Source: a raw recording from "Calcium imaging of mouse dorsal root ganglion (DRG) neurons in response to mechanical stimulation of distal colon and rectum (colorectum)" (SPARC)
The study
The authors stimulate the mouse colorectum mechanically and chemically while imaging calcium in dorsal root ganglia (DRG) still connected to it, to characterise the sensory neurons and locate them across thoracolumbar and lumbosacral ganglia.

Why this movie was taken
It is one of many recordings collected across ganglia, mice and stimuli; it was not chosen for what it shows and may be uneventful. It shows the S1 DRG of a male mouse (23.8 weeks, saline group), ex vivo, widefield. VGLUT2 sensory neurons express GCaMP6f (brighter when calcium rises). Only a small share of a ganglion's neurons serve the colon. The stimulus, read from the file name, is probably graded distension (15 to 60 mmHg); onset times are not recorded. Top: fluorescence, reduced in size. Bottom: same field, aligned, each spot's rise over baseline relative to its surroundings (black none, white 11%), lightly smoothed. It hides field-wide changes; focus shifts, movement or debris can light it up; rings or crescents are probably dust. 175 frames, about 35 s (estimated), one in 12 kept, so brief events can be missed. Scale unknown.

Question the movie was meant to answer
Do any neurons in this ganglion change their calcium signal during the recording, and if so where and when?

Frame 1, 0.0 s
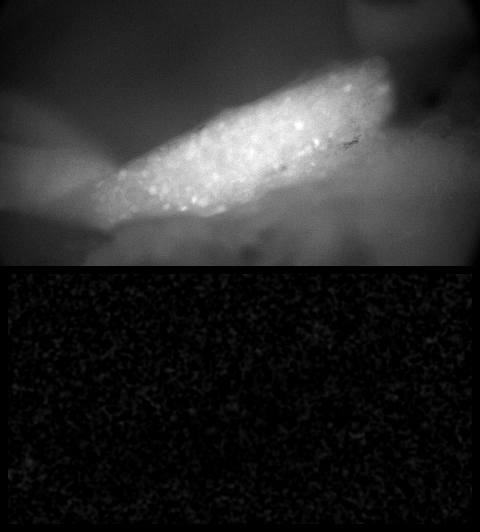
The S1 dorsal root ganglion houses the cell bodies of sensory neurons, each sending one axon branch to the periphery and another to the spinal cord. Colorectal afferents are a minority here; in other work, sacral ones reach the distal colon and rectum largely through the pelvic nerve. Stretch of the gut wall opens mechanically gated channels in their endings, and spikes travel toward the cord and also invade the soma, where voltage-gated calcium channels open. GCaMP6f in the VGLUT2 neurons binds that calcium and brightens within a fraction of a second, fading more slowly. Distension, if applied as the file name suggests, asks which neurons sense stretch and at what pressure.

The ganglion now appears quiet. Its somata pack into an elongated body that narrows at one end, probably toward a root or nerve, with the out-of-focus tissue around it. Several somata along one margin and near the narrow end are brighter than their neighbours, but steady brightness may reflect more indicator, higher resting calcium or a shallower position, so it is not evidence of firing. The change map shows only weak speckle, equally outside the ganglion, and no soma-shaped rise. A uniform rise across all neurons would be hidden in this map.

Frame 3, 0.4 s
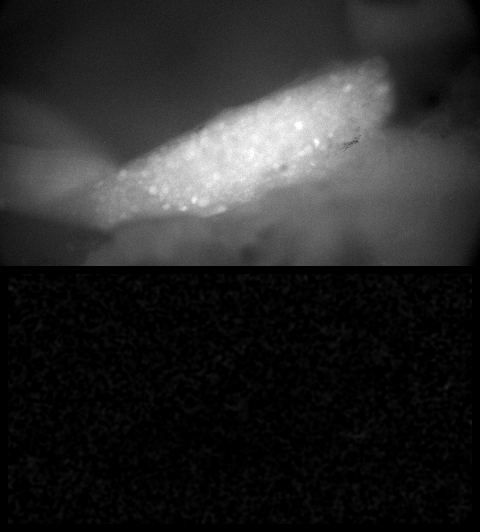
The ganglion's neurons stay at rest as far as these frames can show. No soma rises above its neighbours in the change map over 0.4 s, and the brighter cells along the margin and near the narrow end keep the same relative brightness, which fits steady differences in indicator or depth better than firing. A burst of spikes invading a soma should lift GCaMP6f within a few hundred milliseconds and then decay over a longer time, so a strong response starting at the beginning of this interval would probably have begun to show. A single spike, or a small calcium rise in a deep cell, could still be lost in the speckle.

One faint crescent persists, but it lies in the out-of-focus tissue just outside the ganglion and is probably dust rather than a neuron. The silence does not tell us whether colorectal afferents are insensitive, because distension may not have started.

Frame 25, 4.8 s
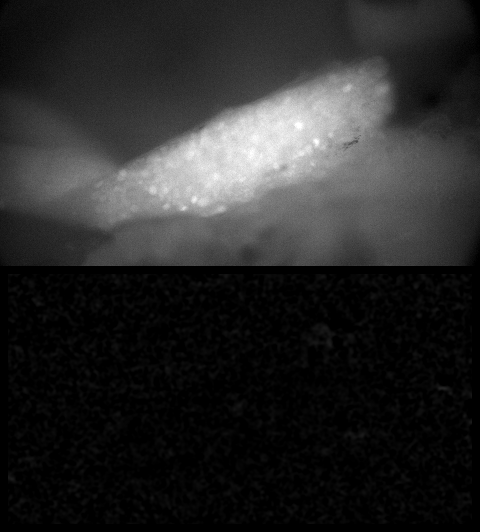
The ganglion's neurons still give no convincing calcium response by 4.8 s. A faint patch comes and goes at the ganglion's edge near its broad end: it shows at 1.2 to 2.6 s, is nearly lost by 3.4 to 4.0 s, and is back by 4.4 s. It is ragged, wider than a single soma, and straddles the margin. A faint streak in the tissue beyond that end brightens at about the same times. A shared rise in tissue outside the ganglion argues for slight movement or a focus shift, perhaps from bath flow or the attached gut, rather than spikes invading a soma. Weak activity in cells beneath the patch cannot be excluded.

The bright marginal somata stay steady, further supporting fixed differences in indicator or depth. Whether any distension has begun remains unknown, so this says nothing yet about stretch sensitivity.

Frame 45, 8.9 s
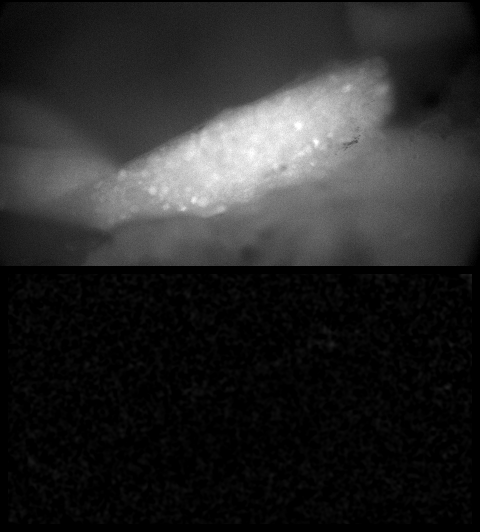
The ganglion's neurons remain without a convincing calcium response through 8.9 s. The patch straddling the edge near the broad end is clearest at 6.2 to 6.8 s and much weaker by 7.4 s, while its outline breaks up and shifts. A soma filling with calcium should brighten as one fixed, rounded cell and fade smoothly, so this still fits slight movement of the margin or overlying tissue better than firing. The streak in the tissue beyond that end also recurs, but it remains visible at 8.2 s when the patch is weak, so the two places may shift separately.

From about 7.6 to 8.9 s the area beside the ganglion dims by 1 to 2%, faster than its slow earlier decline. A gut beginning to stretch could displace the preparation this way, but so could bath flow. The bright somata along the margin and near the narrow end show no rise of their own. If distension has begun, it has not yet recruited any visible neuron strongly, though responses in deep cells or between the sampled frames could be missed.

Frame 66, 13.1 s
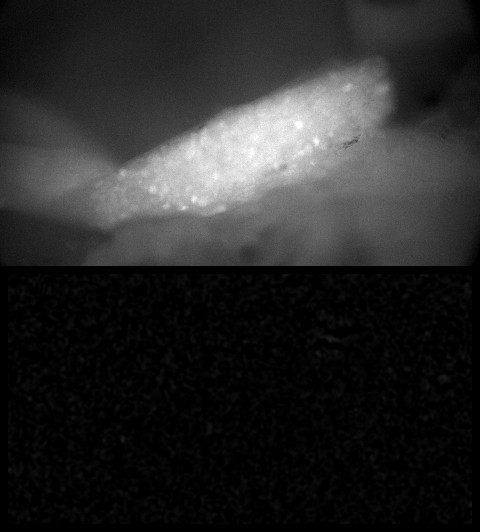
One neuron at the ganglion's edge is firing in separate bursts or single spikes, the first calcium response here. A compact, soma-sized rise appears beside the dark flecks, beyond the bright marginal somata toward the broad end. It emerges by 9.3 s and then peaks three times, near 10.1, 10.9 and 11.8 s, falling by up to half in between and lost by about 12.5 s. Each peak lifts the soma about 5% against its neighbours. A quick rise and a slower fall are what brief calcium entry and GCaMP6f unbinding should give; in a similar preparation one spike raised the signal by more than 3% (PMC6513768), so each peak may be only one or a few spikes. The cell keeps its place, and movement of the flecks explains repeated peaks poorly.

The area beside the ganglion stays dimmer until 12.5 s and then brightens, just as the firing ends. A distension step that displaced the tissue and excited the cell would link the two, but that is a guess. The patch at the opposite margin narrows into a streak alongside dark bands by 13.1 s, so movement continues there. No other neuron clearly joins in, and nothing yet identifies the cell as a colorectal afferent.

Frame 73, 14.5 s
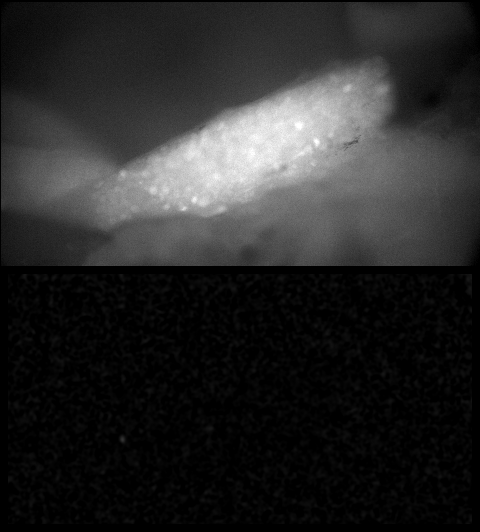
A soma at the ganglion's margin, where the body begins to narrow, brightens slightly, but it makes a weak case for firing. A compact rise sits on one of the steadily bright cells there. It creeps up over about three seconds, is still only about 1% at 12.3 to 13.1 s, and reaches nearly 2% by 14.5 s, holding its place. GCaMP6f steps up within a fraction of a second of a spike, so so slow a climb needs a gradual increase in firing, or a bright soma shifting slightly in position or focus.

The edge patch near the broad end and the rise in the tissue beyond it fade by 14.1 s, just as this cell becomes clearer, and the area beside the ganglion, brighter since 12.5 s, starts to dim again by 14.5 s. The tissue is therefore still settling, which favours movement. Other bright somata show no matching rise, which leaves weak activity in this cell possible.

The neuron beside the flecks, the better responder so far, stays silent. Neither cell can yet be tied to distension.

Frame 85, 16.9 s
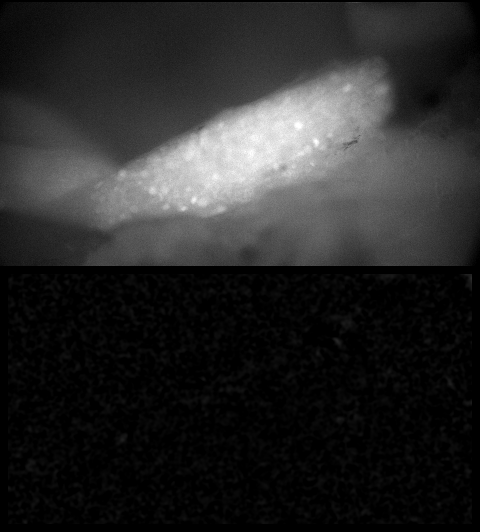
The neuron beside the dark flecks probably fires twice more, weakly. A faint rise appears at its exact position at 15.3 to 15.7 s, is gone by about 16.3 s, and reappears at 16.7 to 16.9 s. Each lifts the soma by 2 to 3% against its neighbours, about half the size of its earlier peaks, which would suit an isolated spike sampled late in its decay. Edge movement continues nearby, so neither event is certain alone, but their place and brevity match the earlier firing.

The soma where the ganglion narrows loses only about a third of its small rise, from nearly 2% at 14.5 s to a little over 1% by 15.3 s, and then holds there, looking slightly drawn out at 16.9 s. Calcium cleared after a few spikes should return toward rest within a second or two, so a lingering plateau that changes shape fits a shift in position better.

The ganglion's edge near the broad end is probably moving again: from 15.7 s a thin streak along it shortens and changes angle, with a ragged patch just outside. The area beside the ganglion also dims again from about 14.5 s. A second stretch step could cause this and the renewed spikes, but its timing is not recorded.

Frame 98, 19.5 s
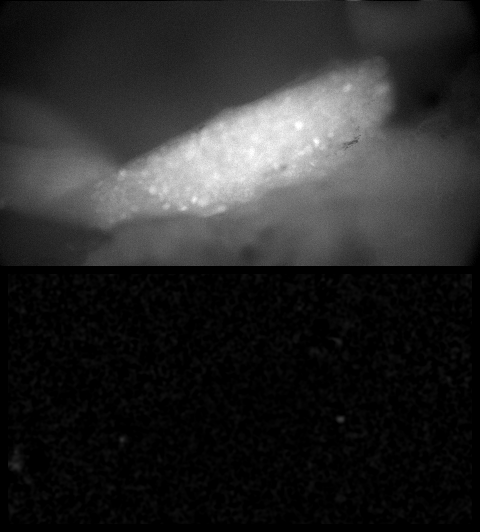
The neuron beside the dark flecks is firing again, in a series of steps. Its compact, rounded rise emerges by 17.7 s and climbs through three peaks, near 17.8, 18.5 and 19.1 s, each slightly higher than the last, from about 3.5% to nearly 7% against its neighbours. Spikes arriving before calcium is cleared would pile up like this; in a similar preparation GCaMP6f signals began to sum when spikes came faster than one every two seconds (PMC6513768). The edge near the broad end flickers separately, and its patch weakens as this cell peaks, so movement is a poor explanation.

A much fainter rise, about 1%, appears just deeper in the ganglion from about 18.3 to 19.3 s. It could be a second neuron starting to respond, but is too close to the speckle to count.

The soma where the ganglion narrows keeps its weak rise, compact again at 18.1 to 19.5 s; low firing and a small lasting shift both remain possible. A ragged rise in tissue beyond the narrow end is probably drifting debris or movement.

The area beside the ganglion, dim since about 14.5 s, brightens at 18.9 s, close to this cell's last peak. A step of gut stretch ending then would fit.

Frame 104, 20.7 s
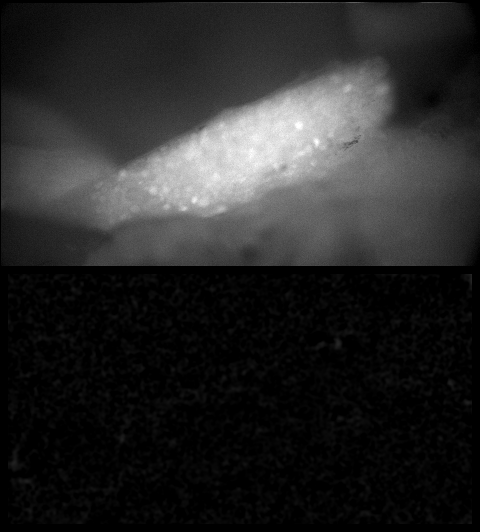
The neuron beside the dark flecks is clearing its calcium after a short bout of firing. Its compact rise dims steadily from 19.3 s, is barely visible by 20.1 s and is lost in the speckle by 20.3 s, without changing place. Fewer spikes would close calcium channels, leaving pumps and internal stores to lower calcium as GCaMP6f releases it; a fade within one to two seconds is usual in such somata (PMC6513768). The faint rise just deeper in the ganglion fades with it.

The soma where the ganglion narrows behaves differently: its weak rise strengthens slightly, to about 2%, while the other fades, then falls by a third and smears out at 20.7 s. It is strongest while the area beside the ganglion is bright and weakens as soon as that dims, which points to tissue position more than to firing.

At 20.5 to 20.7 s the whole preparation shifts abruptly, the largest jump so far: the aligned field's borders move, ragged edge patches return, and the area beside the ganglion dims by 3 to 4%. A strong new distension step would do this, though the stimulus is not recorded. No other neuron has yet clearly joined in.

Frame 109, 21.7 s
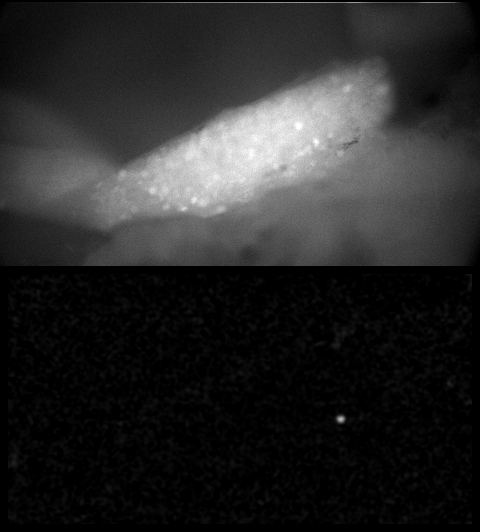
The neuron beside the dark flecks is now firing strongly, far beyond its earlier weak bouts. A round, soma-sized rise stands out by 20.9 s and climbs in every frame to roughly 7 to 8% at its core by 21.7 s, still without a peak, and the cell itself has become a distinct bright soma in the fluorescence. GCaMP6f can report a single spike within a fraction of a second, so a climb lasting about a second points to a sustained train, with calcium entering through voltage-gated channels faster than pumps clear it.

Movement explains this poorly. The edge patches flare at 20.9 s and then change little or fade slightly, while this cell keeps brightening in place.

No other soma joins in, and the weak rise where the ganglion narrows dies away. The climb begins within about 0.2 s of the abrupt shift of the preparation at 20.7 s, and the area beside the ganglion stays dim. Two weaker bouts also came while it was dim. A stretch of the gut that tugs on the tissue and excites this neuron's endings is therefore becoming the likeliest explanation, though spontaneous firing cannot be excluded.

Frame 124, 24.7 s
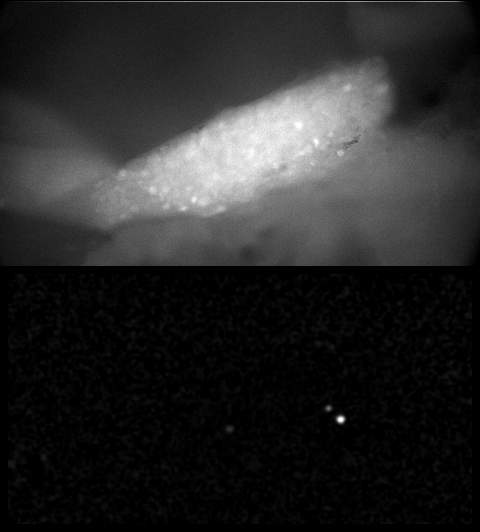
Activity is spreading from one neuron to a small, scattered group. The cell beside the dark flecks keeps firing: its core reaches the map's 11% ceiling by about 23.3 s, and in the fluorescence its soma levels off there at 15 to 18% above its neighbours. A plateau means calcium entry from continuing spikes is now balanced by clearance.

A second neuron, slightly deeper into the ganglion, joins by 22.7 to 22.9 s, about two seconds after the first, and strengthens to about 4% by 24.5 s. It is a separate, round, fixed spot that is also visible as a rise in the fluorescence, so scattered light from its neighbour is unlikely. A third, fainter soma-sized rise in the ganglion's middle appears around 23.3 s, sinks by 24 s and returns to about 2% at 24.7 s; two separate bumps suggest a few spikes. The edge patches have quieted, arguing against movement.

The area beside the ganglion has stayed dim and fairly steady since the shift at 20.7 s, as if a stretch were being held. Staggered onsets under a steady stretch could reflect different thresholds or slower recruitment of some endings, but without stimulus timing that is a guess. Most neurons, including the one where the ganglion narrows, show no local rise.

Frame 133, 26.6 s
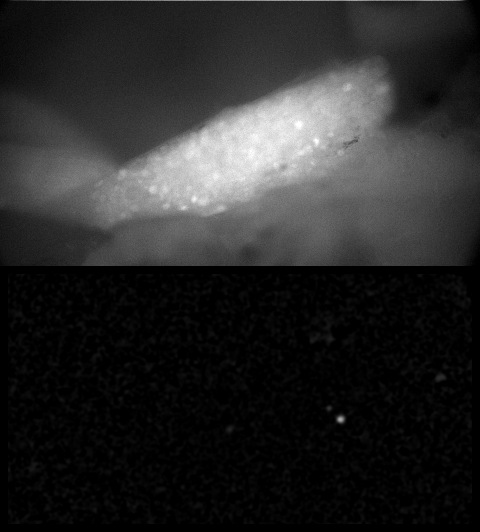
Three neurons reach their peak and then begin to clear their calcium together. The cell beside the dark flecks holds its plateau until about 25.7 s, both at the map's ceiling and in the fluorescence, then dims in every frame to roughly 7% at its core by 26.6 s. The second neuron holds about 4% and falls to under 2% over the same second. The one in the ganglion's middle strengthens to nearly 3% by 25.5 s, then halves by 26.6 s in one fixed spot, so it is more likely a real response than it first seemed.

Onsets were staggered but the falls nearly coincide, which suggests a shared drive was withdrawn. At that moment, 25.7 s, the area beside the ganglion brightens by about 1%, five seconds after it dimmed. In earlier work on such preparations, distension was applied in 5 s steps (PMC6513768), so the gut pressure has probably just been released, letting mechanically gated channels close. Ragged patches return at the broad end and beyond it, as expected if the tissue moves back, while the active cells keep their places and round shapes.

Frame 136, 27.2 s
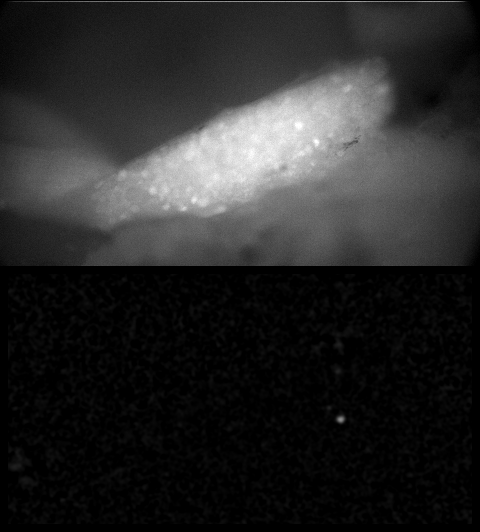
The neuron beside the dark flecks is still clearing its calcium, and this group response is fading. Its core slips from roughly 7% to 6%, still round and in place, and the fall flattens at 27.0 to 27.2 s. After its weak bout near 19 s the signal was gone within about a second; this longer fade fits a larger calcium load, which in other sensory neurons mitochondria take up and release slowly, prolonging recovery. Spikes continuing at a lower rate would look the same.

The second neuron sinks to about 1% and the one in the ganglion's middle is nearly lost. Both started from smaller rises, so their earlier return needs no difference in drive.

A faint, small spot appears inside the broad end at 27.0 to 27.2 s. The same place lit up weakly near 22.7 and 25.3 s, so it may be a neuron firing an occasional spike, although the ragged edge patch shifts close by. At 27.2 s the area beside the ganglion dims abruptly again, as it did just before the strong bout at 20.7 s, so another step of stretch may be starting.

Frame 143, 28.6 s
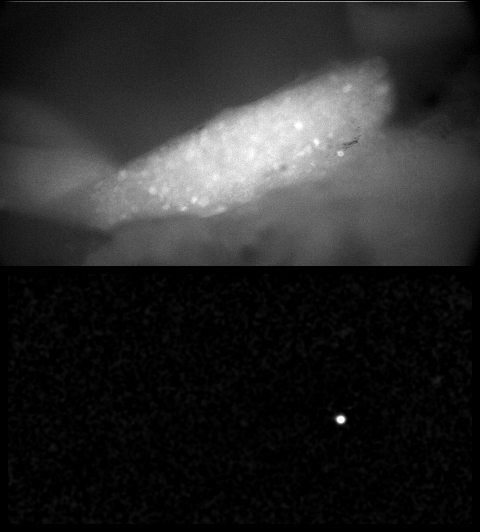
The neuron beside the dark flecks has started a new, stronger bout of firing before clearing the calcium from its last one. Its rise turns upward by 27.4 s and reaches the map's 11% ceiling by about 27.8 s. In the fluorescence the soma goes on brightening to about 26% above its neighbours by 28.2 s, against 15 to 18% in the last bout. Getting to the ceiling in about half a second, against more than two seconds before, points to a denser spike train, helped by leftover calcium. Movement is a poor explanation, because the edge patches quieten as this cell brightens in place; a faint streak along the flecks may be slight shifting there.

The upturn comes within about 0.2 s of the sudden dimming beside the ganglion at 27.2 s. A second strong stretch, probably at higher pressure, would explain both the timing and the larger response, though the pressure itself is not recorded.

Its deeper neighbour rises only to about 1.5% at 27.8 s and sinks again, and the neuron in the ganglion's middle does not return. The neighbour joined late before, so it may yet follow.

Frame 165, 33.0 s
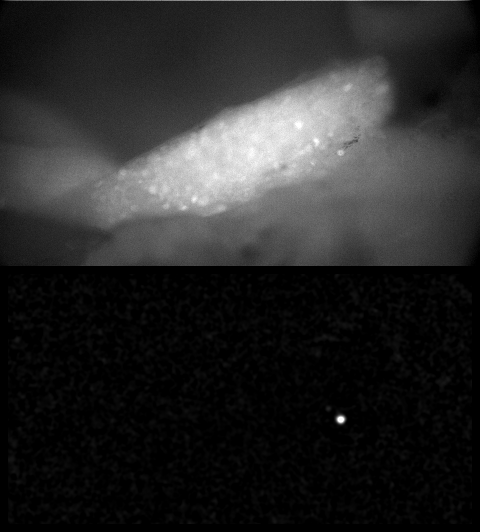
The neuron beside the dark flecks keeps firing in its longest bout, but its calcium is already easing. The map stays at its 11% ceiling from about 27.8 s through 33.0 s, while in the fluorescence the soma peaks at 28 to 29% above its neighbours around 29 s, settles to about 26% by 31 to 32 s and falls to 22 to 23% by 33.0 s. The slow decline fits adaptation of the ending or its firing during a held stretch.

Its deeper neighbour has rejoined, as I thought it might. It reappears by 28.8 to 29.0 s, well over a second after the first cell, and peaks at about 2% near 29.1 s, 4% near 30.8 s and 3% near 32.1 s before falling to about 1.4% at 33.0 s. These separate bumps look like single spikes or short groups of them.

Both cells turn down together after about 32.2 s, when the area beside the ganglion brightens again, five seconds after it dimmed. The same order in both bouts, and falls that again coincide with this change, fit a shared drive with a higher threshold or slower recruitment in the neighbour, most likely a stretch step that ended. The neuron in the ganglion's middle stays silent, so recruitment is not fully repeated.

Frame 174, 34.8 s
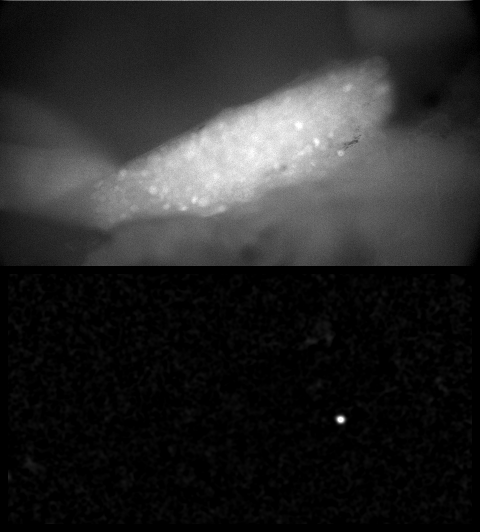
The neuron beside the dark flecks still holds high calcium as the recording nears its end, but it is declining, while its deeper neighbour has cleared its own. The first cell's core stays at the map's 11% ceiling through 34.8 s, seven seconds into this bout. Beneath that ceiling the saturated core keeps shrinking and the soma falls in the fluorescence from about 22% to 20% above its neighbours. This is slower than the fall after the first strong bout, so some firing may outlast the drive, or mitochondria may be releasing a larger load. The neighbour fades from a faint rise at 33.0 s to the speckle by about 33.8 s and does not return.

Ragged patches reappear along the broad end's edge and beyond the narrow end, probably slight movement, but the active cell keeps its place and round shape.

So one neuron clearly responds, in two weak bouts and then two strong ones, from about 20.9 and 27.4 s; its neighbour probably joins both strong bouts, later and more weakly, and a mid-ganglion cell the first. The strong bouts begin and wane with abrupt changes beside the ganglion, so they are probably stretch-evoked, but without a pressure record, stretch sensitivity and colorectal identity remain unproven.

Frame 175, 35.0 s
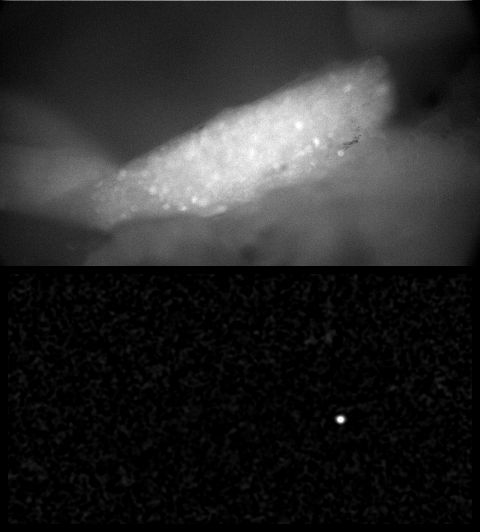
The neuron beside the dark flecks does not visibly change over the last 0.2 s: its core is still at the map's 11% ceiling, round and in place, and its soma stays about 20% brighter than its neighbours than at rest. So short an interval adds nothing to the slow decline of the last two seconds, and the recording stops before the cell returns to rest. Continued low-rate spiking or slow calcium release from mitochondria could both hold the signal up.

Its deeper neighbour and the mid-ganglion cell stay in the speckle, and no other soma joins in. The weak, ragged patch near the broad end's edge still looks like movement. If the change beside the ganglion at 32.2 s marked the end of a stretch, this cell's calcium has outlasted it by nearly three seconds, but full recovery, and whether firing stops with the stimulus, is not captured.

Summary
Sensory neurons in the S1 ganglion carry signals from the periphery to the spinal cord. Spikes that invade a soma open voltage-gated calcium channels, and GCaMP6f reports the calcium until it is cleared. The ganglion was quiet for about 9 s. A neuron beside the dark flecks then gave brief, separate calcium rises, three between 9.3 and 12.5 s and more, growing, between 15.3 and 20.1 s. Peaks of about 5% fit one or a few spikes each (a spike gives over 3% in a similar preparation, PMC6513768). A soma where the ganglion narrows brightened slowly by up to 2% (about 12 to 21 s), probably through tissue movement.

From 20.9 s the neuron beside the flecks probably fired in a sustained train, levelling off 15 to 18% above its neighbours until 25.7 s. It fell by more than half by 27.2 s, then rose to 28 to 29% by 29 s and had eased to 20% at the end. A slightly deeper neighbour probably joined both strong bouts (22.8 to about 27 s, 28.8 to 33.5 s), later and more weakly. A mid-ganglion cell probably joined the first. The other somata showed no convincing local rise.

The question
Yes: at least one neuron changes its calcium signal. It lies at the ganglion's margin beside the dark flecks, toward the broad end. Its soma is inconspicuous at 0.0, 13.1 and 20.7 s, stands out in the map at 27.2 s, and is distinct in both views at 35.0 s. It stays round and in place, which movement explains poorly. Its neighbour is a probable responder, faint at 27.2 s and clearer at 24.7 and 30.8 s; the mid-ganglion cell is weaker, clearest near 25.5 s.

The bouts are probably stretch-evoked. The area beside the ganglion dims and recovers four times, at roughly 8 to 12.5, 14.5 to 18.9, 20.7 to 25.7 and 27.2 to 32.2 s. That matches four distension steps of 5 s, as used in such preparations (PMC6513768), and a shear recording of this ganglion lacks the pattern. The main cell's four bouts fall mostly within these periods and grow from the first two to the last two. Weak, deep, brief or field-wide changes could be missed, and without a pressure record stretch sensitivity and colorectal identity remain unproven.

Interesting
1. The main neuron responds weakly in the first two periods, strongly in the third and most strongly in the fourth, as a stretch afferent coding pressure would. In another distension recording of this ganglion, a cell at the same place responds only in the last two periods. My confidence in the link is moderate to good. Record pressure alongside calcium and shuffle the step order, to separate pressure from repetition.

2. The neighbour follows the main neuron in both strong bouts, by about two and then over one second. Different thresholds or slower recruitment could cause this, as could signalling between nearby somata and satellite glia through gap junctions and purinergic receptors, for which there is evidence in these ganglia (PMC4602093). Confidence is low to moderate. Repeat pressure steps with recorded timing, then block gap junctions or purinergic signalling.

3. After the third period the main cell's calcium falls quickly, but after the fourth it is still high nearly three seconds later. Firing may outlast the stretch, or mitochondria may release a larger load slowly. I am confident of the difference but not its cause. Longer recordings at full frame rate with an electrode in the soma would distinguish them.

